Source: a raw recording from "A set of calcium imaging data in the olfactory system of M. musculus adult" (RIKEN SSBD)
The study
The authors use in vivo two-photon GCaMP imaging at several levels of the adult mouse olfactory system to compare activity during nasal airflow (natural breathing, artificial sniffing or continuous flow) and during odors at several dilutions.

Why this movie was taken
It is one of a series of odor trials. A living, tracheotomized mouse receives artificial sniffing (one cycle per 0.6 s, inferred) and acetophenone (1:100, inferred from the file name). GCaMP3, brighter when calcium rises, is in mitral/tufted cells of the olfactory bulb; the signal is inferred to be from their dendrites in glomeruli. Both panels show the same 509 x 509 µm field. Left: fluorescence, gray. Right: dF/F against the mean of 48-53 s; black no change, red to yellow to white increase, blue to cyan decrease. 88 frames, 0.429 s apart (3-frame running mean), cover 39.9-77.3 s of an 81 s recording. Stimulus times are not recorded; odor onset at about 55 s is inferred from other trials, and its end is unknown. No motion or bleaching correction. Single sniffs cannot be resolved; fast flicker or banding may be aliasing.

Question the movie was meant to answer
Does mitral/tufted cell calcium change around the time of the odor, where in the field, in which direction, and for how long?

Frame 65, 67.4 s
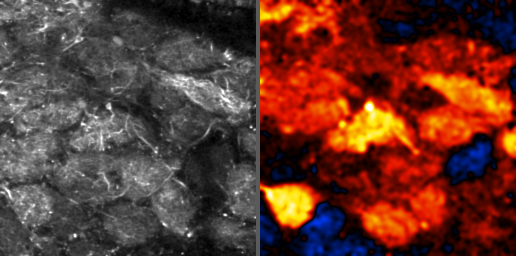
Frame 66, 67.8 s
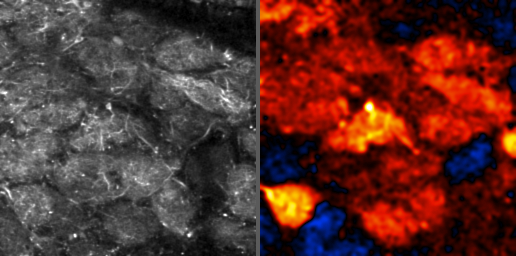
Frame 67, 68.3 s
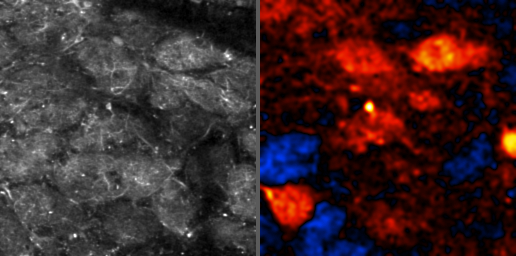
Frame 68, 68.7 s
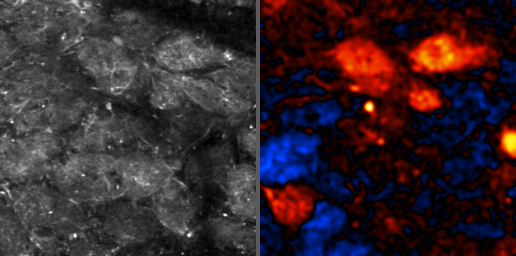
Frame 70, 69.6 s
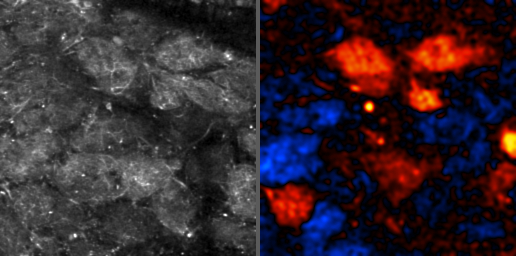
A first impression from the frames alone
Weakly responding glomerulus rises sharply as its strongly driven neighbour collapses. Seen: this glomerulus is at or just below reference at onset and only weakly positive (about 14% per the notes) later in the odor. It then brightens across its whole outline at 67.4-68.7 s to about 40%, while the elongated glomerulus falls to baseline. Established: mitral/tufted cells can show offset excitation, and glomeruli interact through periglomerular, short-axon and granule cells. Inference: the neighbour's activity, or a shared inhibitory pool, caps this channel during the odor. A receptor-specific off-response in the sensory axons is equally open. The opposite sign in touching glomeruli argues against optical drift. The earlier notes say the rise repeats in two further trials.

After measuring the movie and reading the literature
A glomerulus that answers when the odor stops
One relay unit in the mouse olfactory bulb barely reacts while a smell is present but brightens sharply, in 3 of 3 trials of one field, when the response of its neighbours ends; such odor-off responses are already known, and nothing here shows that the neighbour was holding it down.

The observation is real, in 3 of 3 trials of one field. The large glomerulus beneath the vessel (T) barely responds while the odor drives most of the field, then brightens over its whole outline as the field-wide response ends. In the gray panel it sits at +9% shortly after onset, +20% late in the odor, and peaks at +70% at 68.7 s; the dF/F panel gives +13% rising to a mean of +32%, near the reader's figures. The elongated neighbour (E) falls from about +100% to slightly below baseline. The two further trials peak at +74% and +71%. The image moves by at most 0.1 pixel, no frames repeat, and trial noise is independent. The running mean can shift the rise by a frame but not create it; light from bright neighbours would have fallen.

The interpretation, that E's activity holds T down, is untested. The tests that it needs (silencing E, imaging the input, a blank, other durations) could not be run. It has some appeal: T shows no onset bump, and a smaller glomerulus (S) on E's other side behaves similarly. But E is not special in time: all three driven glomeruli timed fall together, with T's half-rise inside the time resolution. One rising glomerulus (A) does not touch E and was itself strongly excited at onset. S touches the same E yet rises about half a second later than T and lasts longer. Within T there is no gradient, and before the odor T and E are not anticorrelated.

I then counted. Five of 43 segmented regions, in four glomeruli, rise at offset in all trials. Among weakly responding regions, 4 of 19 touching a large drop rise, against 1 of 8 others. A looser threshold favours contact, 5 of 21 against 0 of 6, so the count is small and does not exclude a specific connection or a shared inhibitory pool.

The best account is an odor-offset response of mitral/tufted dendrites. Whether it arises by release from inhibition in the bulb or is present in the sensory input cannot be decided from one postsynaptic signal; slow washout and valve switching also remain open.

Such responses are in print. PMC13066794 reports mouse mitral/tufted glomeruli that respond at offset, anticorrelated with onset responses, with acetophenone among the odors, and proposes release of inhibition. PMC3578271 found OFF responses in 2% of responding glomerular regions. PMC8059884 cautions that mitral/tufted suppression is usually matched by reduced glutamate input. The source paper was not found, so whether its Figure S4 shows this is unknown. What is left is a clean repeat under artificial sniffing, where sniff bursts, a confound in awake mice, are unlikely.

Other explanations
1. Specific release by E. For: T and S both touch E and rise as it falls; T shows no onset bump; at the 0.3 threshold 5 of 5 rising regions touch collapsing tissue. Against: no gradient within T towards collapsing tissue; A rises without touching E; S and T abut the same glomerulus but differ by about 0.5 s in half-rise and strongly in duration; 15 of 19 weak regions touching a drop above 0.5 do not rise; before the odor T and E are not anticorrelated (residual r -0.10 to 0.02; raw up to 0.31). About 10%, counted within the circuit share. Needs silencing of E: not run.
2. Off-response inherited from sensory axons or glutamate input. PMC8059884's abstract reports that calcium and glutamate signals match closely and suppression is nearly always seen in both. Needs input imaging: not run. About 35%.
3. Falling concentration passes through an excitatory window (non-monotonic tuning, PMC11908152). For: A and N have both on and off bumps. Against for T: no bump at onset, although washout may be slower than onset. Needs other dilutions: not run. About 15%, inside the shares above.
4. Valve switching, airflow change or mechanical response at offset. Against: 38 of 43 regions do not meet the rise criterion. Needs a blank: not run. About 10%.
5. Drift, focus, splice or light spread. Shifts at most 0.1 px, glomerulus-shaped opposite signs, three separate trials. Below 2%.

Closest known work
Nearest, opened: PMC13066794 (passages read): mouse mitral/tufted glomerular dendrites, two-photon GCaMP6f, acetophenone among the odors. Distinct glomeruli respond at onset and offset, ON and OFF patterns are anticorrelated, and the authors suggest release of odor-evoked inhibition. Same: OFF glomeruli with opposite sign to ON glomeruli. Differs: awake mice, 5 s odor, population analysis; the passages read showed no neighbouring-pair analysis. Left as new: only a local example under artificial sniffing, with a count that shows no neighbour rule.
PMC3578271 (passages read): OFF responses in juxtaglomerular cells (3%) and 2% of responding glomerular regions; in the cells, latency follows odor duration. Differs: synthetic dyes, not mitral/tufted specific.
PMC8059884 (passages read): glutamate and mitral/tufted calcium correlate closely within glomeruli; little evidence for lateral suppression. Differs: the passages did not describe offset rises.
PMC11908152 (passages read): non-monotonic mitral/tufted glomeruli attributed to inter- and intraglomerular inhibition. Differs: concentration series, not offset.
PMC3610170 (passages read): apparent responses at odor offset can come from sniff bursts in awake mice. Differs: breathing here is artificial (inferred).
PMC6597857 (abstract only): artificial inhalation dynamics across cell types.

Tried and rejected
Motion, repeated frames, saturation of T and reuse of one recording: none found. Light contamination: cannot produce the rise. Gradient within T towards collapsing tissue: none. Pre-odor anticorrelation of T with E: none. Trial covariation: E drop 1.01/1.04/0.87 against T rise 0.48/0.50/0.43, nearly the same ranking, but n = 3 and uninformative. Half-time order of T and E: unresolved. Neighbour count by segmentation (a check failed on a software option): no excess at thresholds 0.5 and 0.8, an excess of 5 of 21 against 0 of 6 at 0.3; Spearman of rise with neighbour drop -0.27, p 0.18. Regions and blocks are not independent glomeruli, so no p value should be trusted.

